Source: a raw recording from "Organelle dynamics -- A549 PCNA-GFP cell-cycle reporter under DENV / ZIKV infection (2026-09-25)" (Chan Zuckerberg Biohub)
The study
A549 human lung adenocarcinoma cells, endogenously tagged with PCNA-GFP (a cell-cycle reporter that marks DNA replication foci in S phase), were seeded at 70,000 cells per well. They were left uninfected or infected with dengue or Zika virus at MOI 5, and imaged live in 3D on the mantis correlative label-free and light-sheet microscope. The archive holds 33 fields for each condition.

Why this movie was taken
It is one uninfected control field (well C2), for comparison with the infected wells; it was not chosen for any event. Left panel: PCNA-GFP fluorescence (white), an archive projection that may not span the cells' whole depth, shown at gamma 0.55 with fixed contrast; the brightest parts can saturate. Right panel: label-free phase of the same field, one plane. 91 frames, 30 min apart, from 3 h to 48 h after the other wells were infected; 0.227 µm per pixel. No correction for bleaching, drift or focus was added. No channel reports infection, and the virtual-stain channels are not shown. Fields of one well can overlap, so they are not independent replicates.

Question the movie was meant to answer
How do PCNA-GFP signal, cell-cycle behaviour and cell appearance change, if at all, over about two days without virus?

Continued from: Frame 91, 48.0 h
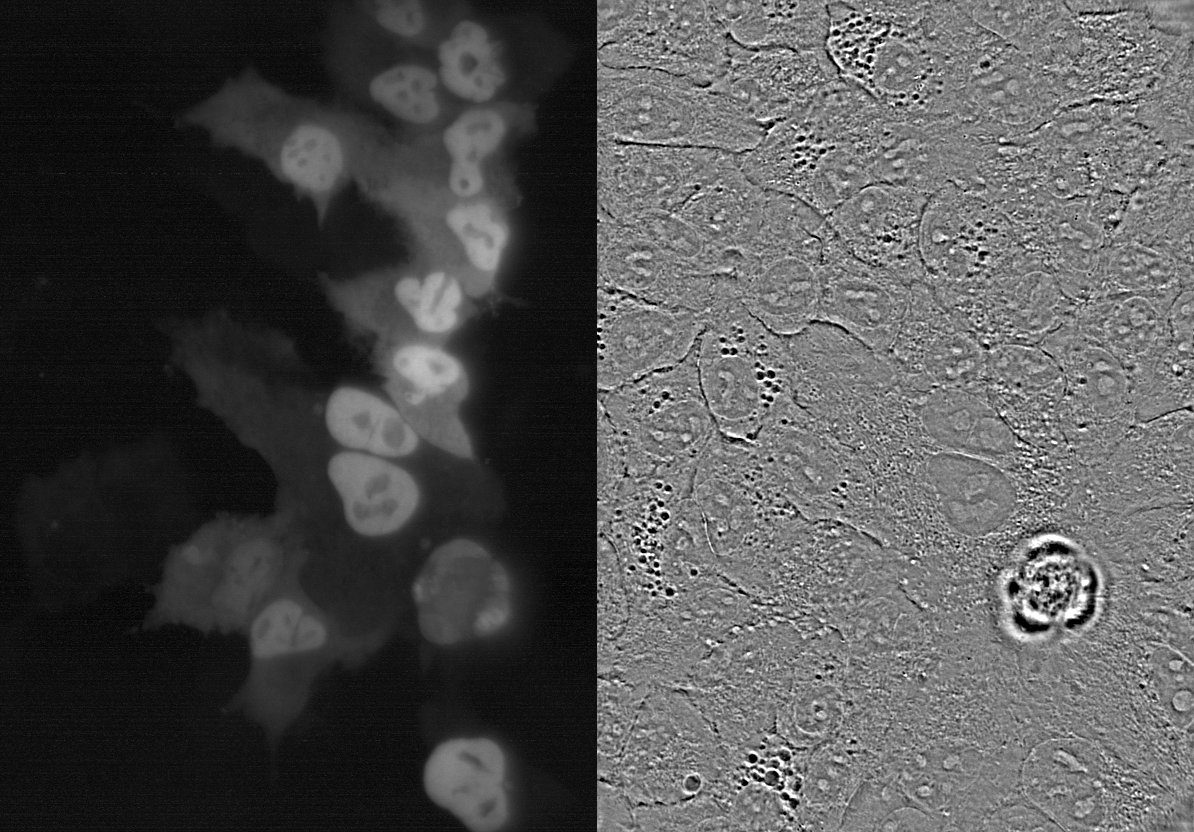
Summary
PCNA clamps load onto DNA at replication sites, so these A549 cells show S phase as nuclear foci, gap phases as smooth nuclei, and mitosis as PCNA spread through the cell. The labelled cells cycled asynchronously. Fine foci gave way to rim-associated and then coarse foci, consistent with the euchromatin-to-heterochromatin replication order known from other cells. The lower cell finished S by 12.5 h and probably divided at 15.0–16.0 h. The large cell replicated from about 12.5 to 26.5 h, rounded at 31.0 h with a branched chromosome pattern and formed four lobes at 31.5 h. These merged into two multinucleate cells; one died from 43.5 h, probably by apoptosis, and the other survived. The presumed upper-right sisters entered S at 17.5 and 19.5 h, reached metaphase at 33.5 and 35.0 h, and produced four daughters. The top, left and top-edge cells followed, with mitosis at 42.5–44 h. One corner nucleus showed no foci for about 30 h. By 48 h the layer was nearly confluent and every labelled nucleus lacked foci.

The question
The movie answers partly. Without virus, cells keep cycling: visible S phase lasts about 14–16.5 h and G2 usually 1–4.5 h (focus series 12.5–26.5, 17.5–33.5, 24.5–41.0 and 29.0–45.0 h; mitoses 15.0–17.5, 31.0–36.0 and 42.5–44.0 h). S phase is longer than the 9.5 h reported for HeLa cells [PMC4829660]. Unlabelled cells also divide to the end. Cells spread and crowd, and one abnormal product dies (43.5–45.0 h). G1 ranged from about 8 to 13 h, so granddaughters still without foci 12.5–14 h after mitosis only hint at late lengthening. Crowding is not shown to stop the cycle: another field of this well, also nearly confluent, has nuclei entering S after 42.5 h and several in S at 48 h. The focus-free ending therefore reflects a few lineages here. Overall PCNA abundance cannot be judged, given saturation, uncorrected bleaching and mostly unlabelled neighbours. One field cannot establish the well's average behaviour.

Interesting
1. The large cell's division fits a multipolar spindle with partial furrow regression, perhaps following polyploidy and extra centrosomes. The branched PCNA-poor bars, four lobes and multinucleate outcome are seen; the spindle and ploidy are inferred. In other work, tetraploid cells with abnormal p53 divide multipolarly more often because they cluster extra centrosomes poorly [PMC3208627]. Centrosome, tubulin and DNA labels would test this, and p53 or caspase reporters could show why one product died.

2. Several nuclei begin S phase with patchy, coarse PCNA that becomes finer within hours. The large nucleus also shrinks by about 13% as foci appear, but the others do not clearly do so. Patchiness could reflect clustered early replication domains. I am moderately confident of the pattern, less of its cause; short EdU pulses with high-resolution PCNA imaging, plus a γH2AX stain to exclude damage, would test it.

3. More cells contain clusters of round, dark vesicles at 48.0 h than at 30.5 h. They may be lipid droplets accumulating with crowding or nutrient depletion, which would matter as a baseline because dengue capsid protein gathers on lipid droplets [PMC2760139]. Confidence is low, since phase contrast also rises through the movie and migration or the single plane could contribute; BODIPY staining across densities, with and without medium replacement, would help.

